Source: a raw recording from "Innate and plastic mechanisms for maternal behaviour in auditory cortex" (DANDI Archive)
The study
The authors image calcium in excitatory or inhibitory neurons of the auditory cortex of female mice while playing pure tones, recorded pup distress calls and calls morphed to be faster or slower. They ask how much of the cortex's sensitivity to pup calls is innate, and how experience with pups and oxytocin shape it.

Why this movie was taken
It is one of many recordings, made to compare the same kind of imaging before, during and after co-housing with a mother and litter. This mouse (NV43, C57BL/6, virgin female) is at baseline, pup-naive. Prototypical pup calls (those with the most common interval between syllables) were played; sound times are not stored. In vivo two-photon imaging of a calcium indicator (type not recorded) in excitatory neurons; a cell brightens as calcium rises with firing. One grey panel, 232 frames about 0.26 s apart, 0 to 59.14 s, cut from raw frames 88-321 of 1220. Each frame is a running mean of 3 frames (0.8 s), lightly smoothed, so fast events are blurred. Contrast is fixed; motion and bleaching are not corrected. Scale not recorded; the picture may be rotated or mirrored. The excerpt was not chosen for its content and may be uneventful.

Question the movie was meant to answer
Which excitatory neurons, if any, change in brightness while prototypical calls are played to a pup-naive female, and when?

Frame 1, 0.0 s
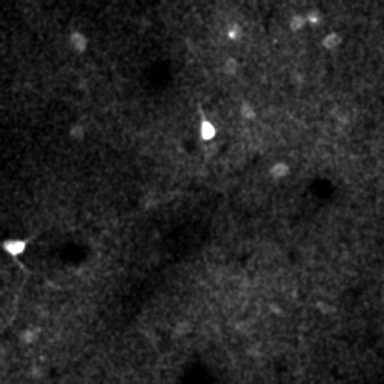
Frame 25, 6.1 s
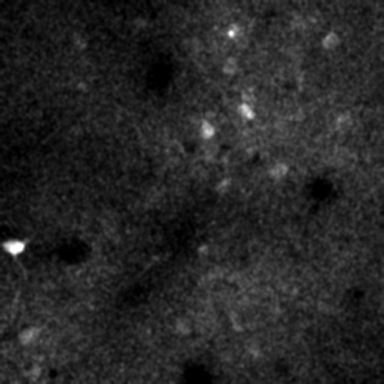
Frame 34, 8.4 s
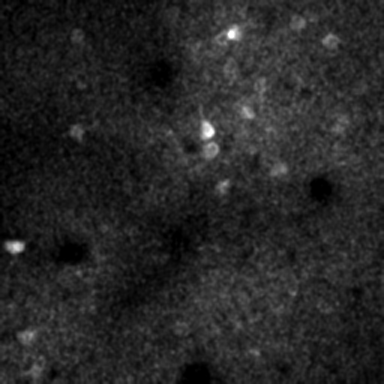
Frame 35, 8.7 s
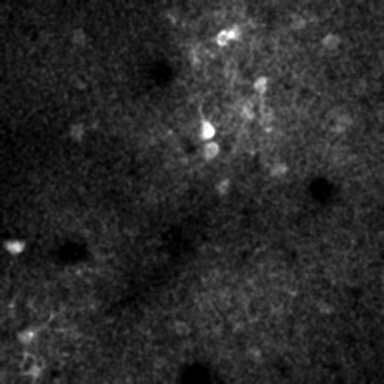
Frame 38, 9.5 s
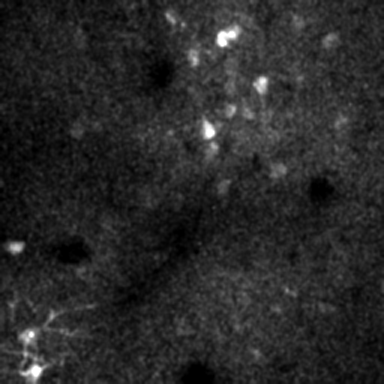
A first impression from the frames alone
Three distant neurons are bright together at 0, about 20 and about 42 s. Seen: the flaring cell near the upper edge is a bright compact body at 0.0, 20.2-20.5 and 42.2 s, the same times the central and edge neurons are both high. The notes linked it to them only near 20 s. Against a fixed group: the edge cell burst without it near 6 and 14 s, the central neuron without it near 8 and 55 s, and it rose weakly without them near 33 s. Inference: common intermittent input, from a call or a brain-state change, may reach a scattered subset. The spacing is close to 21 s, but three points chosen after viewing cannot establish a rhythm, and onsets before 0 s are unseen.

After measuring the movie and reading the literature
Three distant spots sometimes light up together
Two nerve cells and a small bright spot far apart in a mouse's hearing cortex are bright together at about 0, 20 and 42 seconds, but only one of these is a clear joint start, and the overlap is no more than a search of many active cells can turn up by luck.

What cannot be tested comes first: sound times and behaviour are not stored, so neither calls nor brain state can be assigned as cause.

Excitatory neurons in this field of auditory cortex fire intermittently, and two are very busy. The reader saw a central neuron, an edge neuron and a small flaring body bright together at about 0, 20 and 42 s. Registered traces confirm joint brightness at 3 of 3 times but a clear joint onset at only 1 of 3, 42 s. At 0 s edge and flare are already fading; at 20 s the edge leads by about 1 s and the central cell gives a modest bump. Movement is at most 1.6 px, the static background is unchanged, and the soma beside the flare does not rise with it at 20 or 42 s. The flare is half a soma wide, so it may be a process or the cap of a cell (inference).

Is this more than luck? The edge cell is high for 44% and the central for 30% of the clip, so joint brightness gives p=0.12. Shared rises give p=0.002-0.009 had the triplet been named beforehand, but with all 969 triplets allowed p is 0.69-0.86. The same test strongly finds another group, at about 9 and 39 s (family p below 0.002).

Evidence against my reading deserves equal weight. Removing the average activity of other cells does not weaken the triplet here, and leaving out the 42 s event still gives p=0.013-0.045. General synchrony therefore does not explain it. In rec_15981021, the only other recording where the three could be matched, they rise near-jointly at about 22.5 s and loosely 11 s, 2 of 5 flare onsets, with p=0.026-0.08 in most tests. There, however, the pairwise statistic falls to p=0.36-0.37 once population activity is removed, and the triplet ranks 80th of 969. No 21 s rhythm appears in pooled onsets.

I favour selection of overlapping busy cells (about 65%); a loose subset with shared intermittent input remains at about 30%. The claim covers three structures in one field of one mouse. The 0.8 s averaging may tighten apparent onsets but does not make seconds-long brightness, and the excerpt hides the first onsets.

The source paper could not be read. The nearest paper opened, PMC6968873, already describes correlated auditory-cortex cells with a partly stable core; nothing beyond this triplet's identity would be new. The full 1220 frames would settle it; the 9/39 s group is the better lead.

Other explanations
1. Common intermittent input to a loosely coupled scattered subset: about 30%. FOR: points (a)-(c) above. AGAINST: order and amplitude vary; 2 of 3 flare onsets here and 3 of 5 there lack one or both partners' onsets; 80th of 969 triplets in the second recording; single-pair p there 0.04-0.21; family-corrected p 0.69-0.86 here.
2. Response to played calls (a form of rival 1, about 10% within it). Untestable: no sound times. Pooled onsets show no excess at 21 s (z=1.05 here, 0.28 in rec_15981021). Best periods disagree: 2.55 or 30.4 s here (p=0.048, the 30.4 s reflecting the 9/39 s group), 5.75 s there (p=0.20).
3. About 21 s rhythm: about 2%. Three points, the first an unseen onset; joint rises about 11.5 s apart in the second recording.
4. Movement bringing the flare into plane: about 3%. AGAINST: small shifts, unchanged static background, neighbour not rising at 20 and 42 s, fast rise and slow decay. Brief axial movement is not directly measured.
5. Flare being a dendrite of the central or edge cell: about 1%. It fires at 33-35 s without them and is silent in large bursts of both.
6. Processing artefact: about 1%. The clip is a raw single-plane recording, no projection. The 3-frame mean (0.8 s) blurs onsets and so can turn near-coincidence into coincidence within about 1 s, but cannot create brightness lasting seconds; further averaging lowered joint frames from 7 to 4. Excerpting cuts off the 0 s onsets and leaves few events.

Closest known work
Nearest: PMC6968873 (opened, passages), Betzel et al. 2019, two-photon imaging of spontaneous activity in mouse auditory cortex; correlated cells form modules, more compact than chance, with a small stable core and a fluctuating periphery. Same: area, method, correlated cells, partial stability between recordings. Differs: weeks of tracking, no pup calls, network statistics. Left as new: nothing established; only the identity of this one triplet.
PMC8376248 (opened, passages), Perez-Ortega et al. 2021: ensembles in visual cortex tested with similar circular-shift surrogates. Differs: area, cell numbers, known stimulus times.
PMC12685297 (opened, passages), Kang et al. 2025: awake mouse auditory cortex; repeats of a sound activate differing sparse, intermingled ensembles. Would fit variable joint events if call-evoked, untestable here.
PMC8387235 (opened, passages): virgin auditory-cortex call responses during co-housing; no cell triplets in passages read.
PMC2214813 (opening only): sparse sound responses in unanaesthetized auditory cortex.

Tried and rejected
- Simultaneous onset at all three times: rejected, 1 of 3.
- 21 s rhythm: rejected.
- In-plane motion as source of the flare: rejected at 20 and 42 s; axial movement not measured directly.
- Bleed-through from the adjacent soma: rejected at 20 and 42 s.
- General synchrony as the cause in this movie: my first reading, rejected by population removal; it holds only for the pairwise statistic in rec_15981021.
- Triplet as an outlying ensemble: not supported after family correction, positive control passing.
- Onset-window tests: p 0.016-0.11 here, 0.013-0.13 in the second recording over four windows; too window-dependent.
- Joint ranking over both recordings: 16th of 969. Triplets with p<0.01 here reach p<0.05 there in 26% of cases against 13% base rate, so some shared structure persists, not specific to this triplet.

